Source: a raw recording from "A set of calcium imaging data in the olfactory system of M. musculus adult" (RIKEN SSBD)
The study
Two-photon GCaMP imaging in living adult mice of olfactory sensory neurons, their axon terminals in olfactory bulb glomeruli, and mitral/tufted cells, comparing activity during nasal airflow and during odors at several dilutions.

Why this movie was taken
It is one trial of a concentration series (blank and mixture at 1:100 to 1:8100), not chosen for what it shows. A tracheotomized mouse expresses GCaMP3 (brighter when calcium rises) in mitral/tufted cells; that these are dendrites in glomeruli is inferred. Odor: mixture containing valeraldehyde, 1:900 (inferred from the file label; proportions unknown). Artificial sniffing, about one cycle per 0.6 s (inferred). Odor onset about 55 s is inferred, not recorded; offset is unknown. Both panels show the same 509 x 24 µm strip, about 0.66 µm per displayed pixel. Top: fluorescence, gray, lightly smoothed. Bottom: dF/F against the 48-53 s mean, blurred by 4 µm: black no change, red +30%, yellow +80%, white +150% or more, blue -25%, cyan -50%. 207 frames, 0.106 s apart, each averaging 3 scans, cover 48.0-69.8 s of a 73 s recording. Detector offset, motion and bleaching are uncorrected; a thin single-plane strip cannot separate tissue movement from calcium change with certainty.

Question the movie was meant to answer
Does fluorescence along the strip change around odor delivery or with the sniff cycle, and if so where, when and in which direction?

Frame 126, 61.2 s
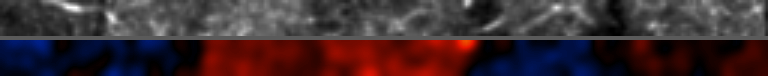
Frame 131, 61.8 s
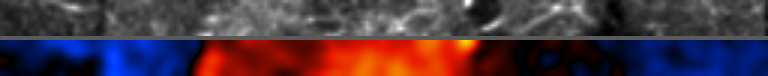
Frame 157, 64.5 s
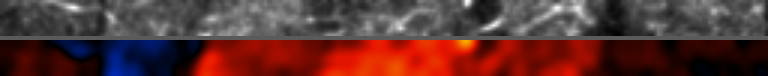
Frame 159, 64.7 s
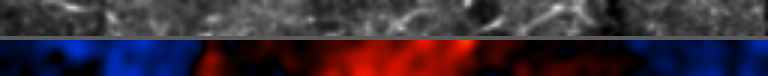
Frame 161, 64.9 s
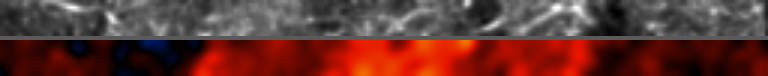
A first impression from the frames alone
Off-like excitation of nearly fixed size across an 81-fold dilution range. The sustained domain climbs from about 60.8 s to about 45% above baseline at 62-63 s and needs about 7 s to fade. According to the earlier notes, its sniff-averaged level reaches 33-40% at 1:100, 1:900, 1:2700 and 1:8100, although the excited territories respond clearly only to stronger odor. An off response that ignores concentration would signal that the odor ended, not how strong it was. Possible causes are a saturated high-affinity input, inhibition that is already maximal at the weakest dose, or airflow drive returning to unadapted sensory neurons. A less exciting cause is solvent or a contaminated odor line shared by all dilutions but absent from the blank.

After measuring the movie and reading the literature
Odor-off burst: similar height, longer after stronger odor
In one mouse's olfactory bulb, a patch that quietens during an odor flares up when the odor seems to end; in four trials spanning an 81-fold range of odor strength the flare reached almost the same height, but it lasted longer in the two stronger trials than in the two weaker ones.

What would settle this is missing: repeats at one dose, a solvent-only control and a stimulus record. What follows is four odor trials and one blank from one patch in one mouse.

The flare is real and belongs to this patch: 4 of 4 odor trials, 0 of 1 blank. Sniff-averaged peaks are +43, +41, +40 and +36% from 1:100 to 1:8100, against +3% in the blank and 1-2% noise. Measured from the level just before the rise, the steps are 37, 43, 38 and 37%. A weak decline with dilution remains, so 'nearly fixed' holds only loosely. A neighbouring patch in the same trials has an off peak falling from +42 to +15%, so the measurement can detect dose. Brief averaging, blur and drift of about a pixel cannot make a change over 100 pixels that lasts seconds; gray and colour panels agree.

The flare as a whole is not of fixed size. Between two and five seconds after the rise it averages about 24-28% in the two strong trials and 7-14% in the two weak ones, well beyond the blank's drift. Half-decay is about 4 s against 1.2-1.4 s. This is a two-against-two difference, not a demonstrated dose law: 1:100 and 1:900 do not separate, and 1:900 is higher early in the tail. Once the adjacent steep-shafted patch is subtracted, the weak tails are within noise; that reference itself drifts in the blank, and only the 1:100 tail clearly survives it.

The most economical account, untested here, is release from inhibition. The dip is about equal at all doses, and sniff modulation, squeezed during odor, returns afterwards at near its previous phase. Against a simple version, the steep-shafted patch dips more deeply yet rebounds less, and the flaring patch has largely recovered before the steep rise. Washout past a high-affinity input would also lengthen tails, but no matching burst appears at onset. Contamination or solvent is the serious mundane rival: the blank seems to precede the strong odors and contains small odor-timed changes next door.

Off excitation of glomeruli suppressed during odor is known in mouse. The nearest paper, PMC13066794, says dependence on concentration and for mixtures remains to be tested; the four-dose comparison is what is left as new. I could not open the source paper, which may already plot these traces. This is a modest lead, not a law.

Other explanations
1. Solvent, contaminated line or carry-over (about 20%). Required test, a solvent-only vial with clean tubing, cannot be run. For: equal dip and burst at all doses is what a shared contaminant would give; file numbers suggest blank first, then 1:100 down to 1:8100, so the blank would not reveal carry-over; the blank has small odor-timed changes in C (-0.06 at 55.6 s, steps of about +0.055 at 61.0 and 61.6 s, step SD 0.018). Against: nothing above noise in D in the blank (+0.018 step, SD 0.014); a fixed contaminant does not by itself explain longer tails after stronger odor, though contaminant plus real odor could.
2. High-affinity excitatory input passing its effective window as odor washes out (about 20%). For: stronger dose, longer tail. Against: no comparable burst as odor rises (at most about +0.04, 1:8100 trace), though onset may be too fast to show it; D dips even at 1:8100; half-decay falls in two pairs instead of even log-dose steps.
3. Motion, focus, projection or display artefact (under 3%). Drift 0.2 px or less in 2700 and 8100, up to 0.8 px in 900 and 1.1 px in 1:100; sharp-bordered uniform domain; gray and colour agree. Three-scan averaging and 4 µm blur are too small to make or equalise a change lasting seconds over 100 px.
4. Indicator or detector ceiling equalising peaks (under 5%). Domain A reaches +0.99 in the same units and D keeps its sniff modulation on top of the burst. An in-cell ceiling of D itself is not excluded.
5. Pure signal of odor end that ignores strength (under 5%): contradicted by the tails.

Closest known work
Nearest: PMC13066794 (opened): awake mouse M/T glomeruli, 5 s odors, off responses anticorrelated with on responses, including rebound after suppression, lasting seconds. Same: suppressed during, excited after, in M/T glomerular dendrites. Differs: single odors at fixed concentrations; it says that scaling across concentration and for mixtures, including magnitude or duration, 'remains to be tested'. Left as new: a four-dose comparison in one domain, similar height and longer tail at higher dose.
PMC3578271 (opened): off responses in juxtaglomerular cells (3%) and glomerular regions (2%), locked to offset by varying pulse length; no off dose series in the passages read.
PMC6397952 (opened): M/T cells signalling concentration decrements, scaling with step magnitude; here initial height barely scales.
PMC11908152 (opened): M/T glomeruli across concentrations, suppression usually stronger at higher dose; measured during odor only.
PMC8059884 (opened): suppressive and diverse glutamate drive. PMC8127944 (opened): cites excitatory rebound when choosing its window. PMC10102049 (abstract only): cockroach off neurons.

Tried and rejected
Detector offset: gray-panel linearised traces give the same near-equality. Baseline differences: resting level about constant (derived from a check, assuming equal black level). Choice of reference: measuring the step from 59.4-60.6 s leaves heights similar. Region choice: five windows, four agree, left edge lower. Bleaching or drift: blank surrogates too small for the tail difference. Dose-dependent latency: 1:8100 rises about 0.5 s late, but its onset dip is also about a sniff late, so dropped. Airflow alone: no D burst in the blank. Continuous log-dose law for tail length: dropped, two pairs only. Subtracting E as a local reference: unreliable, because it drifts in the blank.

